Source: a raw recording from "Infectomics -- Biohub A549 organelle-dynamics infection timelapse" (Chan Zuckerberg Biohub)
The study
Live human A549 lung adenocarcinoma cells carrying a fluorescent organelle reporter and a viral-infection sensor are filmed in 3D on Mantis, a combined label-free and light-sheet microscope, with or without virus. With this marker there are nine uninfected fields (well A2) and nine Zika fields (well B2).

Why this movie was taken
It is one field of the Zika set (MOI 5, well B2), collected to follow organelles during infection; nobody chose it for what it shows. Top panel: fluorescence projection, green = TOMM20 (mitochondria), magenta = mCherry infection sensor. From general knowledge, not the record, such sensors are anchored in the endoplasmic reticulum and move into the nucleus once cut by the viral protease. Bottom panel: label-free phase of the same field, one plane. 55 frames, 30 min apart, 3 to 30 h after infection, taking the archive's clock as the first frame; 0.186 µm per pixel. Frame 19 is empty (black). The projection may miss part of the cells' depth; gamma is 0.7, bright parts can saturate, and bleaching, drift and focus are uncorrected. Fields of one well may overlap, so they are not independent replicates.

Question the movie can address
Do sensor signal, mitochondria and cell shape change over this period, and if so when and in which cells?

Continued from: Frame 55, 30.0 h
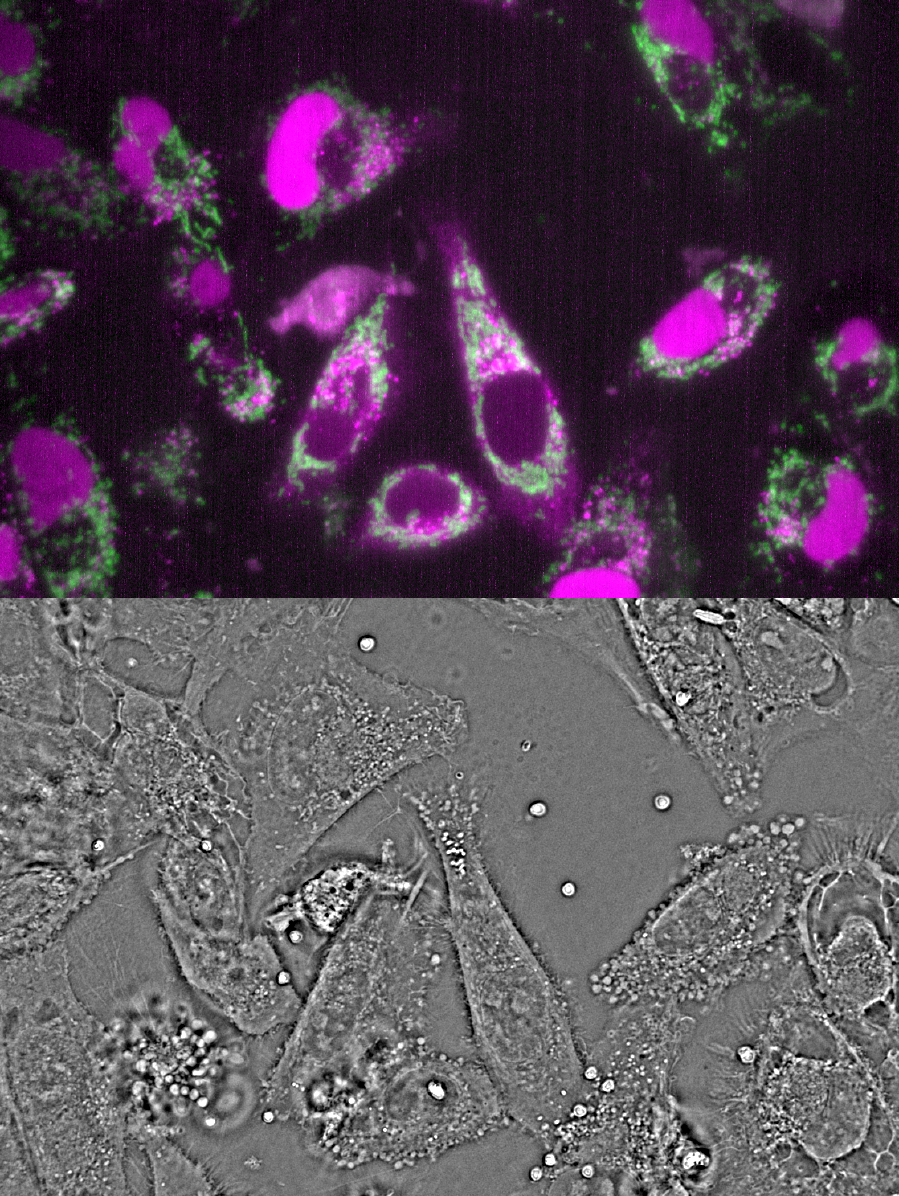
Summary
Zika makes and processes its proteins at the ER. The sensor, presumably ER-anchored, should enter the nucleus once the viral protease cuts it, as shown for a similar reporter [PMC9640912], while TOMM20 follows the mitochondria. From 3 to about 7 h the A549 cells mainly migrate, divide and join contacts, with a nuclear haze like that of uninfected cells. The second island cell's nucleus rises first, by about half at 7.5 h; from about 8 h others follow, and by 25–30 h many are four to eight times their starting level. By 15.5 h two such nuclei curve around rounded, sensor-bearing zones edged by mitochondria, probably viral replication compartments; similar zones appear later in other cells.

Responses differ between cells. The large cell divides by 13 h; its daughters quickly refill their nuclei with sensor and both later border such zones. The lower pair's lineage still largely excludes sensor at 30 h, although one cell divides by 27 h. Cells collapse abruptly, probably by apoptosis, at about 13, 20, 21.5, 24, 27.5 and 30 h. Others contract and respread, but one contracted cell's nucleus shrinks steadily; others keep migrating.

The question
Yes for the sensor, partly for the rest. Nuclear sensor rises in a subset of cells, while the lower pair and low expressor stay level. In two uninfected fields sampled at 4.5, 16.5 and 28.5 h no measured nucleus filled comparably, and a second infected field shows the same filling, so the rise goes with infection rather than time or imaging; fields of one well are not independent. Mitochondria stay spread around the first bright nuclei (10 h), then border juxtanuclear zones (15.5–30 h) or become sparse and punctate in some contracted cells (21–30 h). TOMM20 dims in many cells and partly in uninfected ones too, so dimming is not evidence of infection, and fragmentation, reported in Zika-infected neural cells [PMC7785723], could not be established here. Shape changes include migration and mitosis throughout, compaction from about 16 h, and the collapses listed above. Division, rounding and blebbed margins also occur uninfected; deaths there were not counted, so infection is not shown to cause them. There is no independent viral marker, and expression varies.

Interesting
1. Sensor-filled nuclei bend around mitochondria-ringed zones. Zika may be building replication compartments there; this is fairly likely, since in fixed A549 cells Zika replication vesicles cluster on one side of the nucleus in about 80% of infected cells by 24 h [PMC13288479]. Outside pressure can also dent a nucleus, as the wedged cell did at 25 h, and the Golgi itself gathers on such compartments [PMC13517270]. Staining for double-stranded RNA, NS3 and a Golgi marker, with electron microscopy, would test it.

2. The lower pair's lineage keeps strong cytoplasmic sensor out of its nuclei, even after envelope reassembly at 27–28 h, while the large cell's daughters refilled theirs. These cells may have escaped infection, restricted the virus or been infected late. The exclusion is clear; its cause is unknown. Viral RNA staining after live imaging, with a cleavage-resistant sensor as control, would separate delayed infection from poor reporting.

3. Nuclear brightness does not predict death: dimmer cells died at 13 and 20 h, the sensor-dark low expressor at 27.5 h, while bright, indented cells lasted to 30 h. Clustering of replication vesicles delays death pathways in A549 cells [PMC13288479], so the indented cells may be protected by their compartments. Confidence is modest because few cells are followed. Caspase and membrane-integrity reporters, tracked across infected and uninfected fields with and without caspase inhibition, would test this.

